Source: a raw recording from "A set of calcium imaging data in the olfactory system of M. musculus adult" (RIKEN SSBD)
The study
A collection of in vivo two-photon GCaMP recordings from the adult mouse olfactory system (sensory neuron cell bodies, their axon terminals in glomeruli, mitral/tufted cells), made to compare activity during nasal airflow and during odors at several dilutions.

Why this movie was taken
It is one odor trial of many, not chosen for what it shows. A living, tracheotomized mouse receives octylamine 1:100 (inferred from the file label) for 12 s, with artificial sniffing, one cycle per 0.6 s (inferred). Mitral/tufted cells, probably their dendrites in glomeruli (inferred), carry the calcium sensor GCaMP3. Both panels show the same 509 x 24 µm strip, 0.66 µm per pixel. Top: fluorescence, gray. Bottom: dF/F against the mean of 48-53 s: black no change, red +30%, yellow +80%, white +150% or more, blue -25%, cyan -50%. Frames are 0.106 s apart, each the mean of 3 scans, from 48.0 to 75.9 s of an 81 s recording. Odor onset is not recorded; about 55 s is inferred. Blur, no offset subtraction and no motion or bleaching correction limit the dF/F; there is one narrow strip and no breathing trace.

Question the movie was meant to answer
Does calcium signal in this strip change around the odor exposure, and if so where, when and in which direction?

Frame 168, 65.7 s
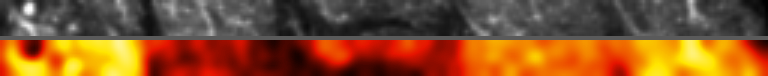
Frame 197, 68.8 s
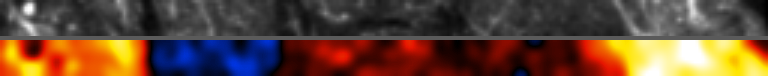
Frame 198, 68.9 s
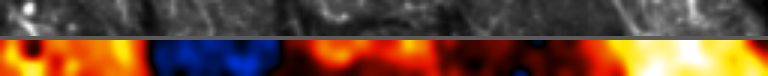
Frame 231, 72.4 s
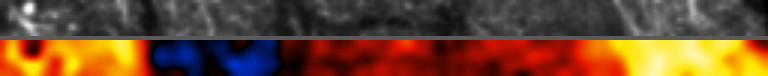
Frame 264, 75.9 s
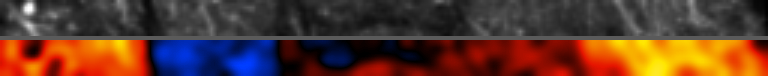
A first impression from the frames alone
An adapted glomerulus restarts about 1.5 s after the inferred odor end, as a train of sniff-locked pulses. Seen: after collapsing below 10%, its calcium steps up within about 0.1 s, grows to about 90% on the second pulse, then shrinks over about five sniffs and reaches baseline by about 74.7 s. The notes state that it recurs at 13.7 s after first response in all four trials. Adjacent territories do not share it. Inference: falling odor concentration could release sensory neurons from depolarization block or saturation, so that they fire again at intermediate concentration. Release from inhibition or recovered sensitivity to residual odor or airflow are alternatives.

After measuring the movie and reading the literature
Fading glomerulus re-fires after one silent sniff
In one spot of a mouse's smell centre, the response to an odor fades during 12 seconds of exposure, goes silent for one sniff when the odor seems to end, and then returns for about seven to ten sniff-timed pulses before dying away, in all four repeats.

The tests that would settle the cause (other odor durations, dilutions, blank air, receptor axons, an odor detector) cannot be run on these files. What follows is one glomerulus in one strip, in 4 of 4 trials.

An olfactory glomerulus pools the dendrites of mitral and tufted cells that share one receptor type. In this strip, glomerulus 2 rises to a dF/F of about 4.5 during octylamine and declines to about 1 or less, still pulsing with each sniff. At 67-68 s, the inferred odor end, the blue territory and G3 drop, G4 rises and G2 falls almost to baseline. G2 misses one sniff, then gives a small pulse, a larger one, and a strongest response within the next sniffs, before fading. After correction for calcium decay the missed sniff is still empty in all 12 trial-by-setting combinations, and 7 to 10 pulses follow. The first restart pulse comes 13.15-13.26 s after the first response in G0.

This is not made by averaging or display. Frames are means of 3 scans, 0.106 s, or nearly six frames per sniff; that can blur a pulse but not remove one sniff and spare the next. The gray panel, which uses no baseline division, shows the same. The excerpt covers the whole gap and restart. The image moves no more than a quarter of a display pixel and the restart map matches the onset map. Sniffing continues.

The cause is open. Air alone barely modulates G2 before odor, so the pulses imply residual odor or raised excitability. Falling residual odor after a brief suppression fits best, at about 0.4. Several measurements weaken it. A smooth fall does not explain the silent sniff. The delayed timing expected of weaker drive disappears with another reference territory, and corrected restart pulses are only 0.95-1.23 times the last pulse before the gap. Release from inhibition is a live alternative: a streak across G3 is bright in the gap and dim in the restart, though in trial 12 it is nearly as bright before the gap. Depolarization block alone predicts no silent sniff. A second puff cannot be excluded, though G0 shows no second rise.

The record has no paper text, and the likely source was not readable. OFF responses are known in mouse M/T dendrites, juxtaglomerular cells and mitral cells. This is a well-resolved new case of a known kind; what remains new is the same excited glomerulus re-firing after one missed sniff.

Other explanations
1. Release from inhibition or post-inhibitory rebound in the bulb, about 0.3; may combine with residual odor. For: several territories change at 67-68 s; a thin streak crossing G3, possibly a process, is brighter in the gap and dim in the restart in 12 of 12 cross-trial tests (mask from one trial, measured in the other three). Against: in trial 12 the streak is already nearly as bright at odor end, so it is not gap-specific there; G0 and G4 stay high through the restart, so any releasing inhibition is not theirs; rebound alone need not last 7-10 sniffs. The streak's link to G2 is only a correlation in time.
2. Release of receptor neurons from depolarization block (first reader's favorite), about 0.13. For: G2 falls from about 4.5 to 1 or less during presumed constant odor. Against: a smooth fall through a bell-shaped response predicts an immediate rise, not a silent sniff; G2 was still pulsing during odor; decay-corrected restart pulses barely exceed the last odor pulse; M/T dendrites do not report receptor-neuron block.
3. Second odor puff from valve or tubing, about 0.12. For: no detector trace; the blue territory falls as at odor onset. Against: G0, first to respond at onset, shows no second rise; G2 ramps more slowly and reaches under half its onset peak.
4. Fixed delay from onset rather than offset, about 0.05. One duration only, so not testable.
5. Motion, focus, bleaching, saturation, averaging or display artefact, under 0.02.

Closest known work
Nearest: PMC13066794 (opened). Mouse M/T glomerular dendrites show OFF responses after odor, inverted relative to ON responses, and rebound excitation after suppression during odor is mentioned. Same: post-odor M/T dendritic calcium. Differs: passages read describe largely exclusive ON and OFF sets; here an excited, adapted glomerulus re-fires. Left as new: the one missed sniff and the sniff-by-sniff ramp in the same glomerulus, one case.
PMC3578271 (opened): juxtaglomerular cells with OFF responses, proved by varying odor duration, the control missing here.
PMC4219419 (opened): mitral cells occasionally show OFF responses, citing Davison and Katz 2007 and Kato 2012.
PMC11908152 (opened): nearly half of M/T glomeruli are less excited at higher concentration, explained by inhibition; no offset passage found.
PMC6397952 (opened): some M/T cells respond to concentration decrements sniff by sniff; spikes, concentration steps.
PMC8059884 (opened): diverse inhalation-linked glutamate input; slow return after offset, no restart in passages found.
PMC4585128 (opened): habituation after 30 s odor; no offset restart in passages read.
PMC5719977 (opened) and PMC8369031 (opened): nothing on offset restart found.

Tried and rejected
My earlier claim that restart pulses come later in the sniff: withdrawn, since it depends on the reference territory. 'Twice the adapted level': narrowed, since calcium build-up contributes. Pulse hidden by calcium decay in the gap: none found. Streak result depending on a mask picked from the same windows: repeated across trials, 12 of 12 same direction from gap to restart. Motion or focus change, duplicates and saturation, sniffing stopping at odor end, restart of only part of G2 and spill-over from neighbors: rejected. Largest-step timing as latency: rejected, it jumps between sniffs. Another movie was requested and is not in the list. First frame-reading attempt failed.

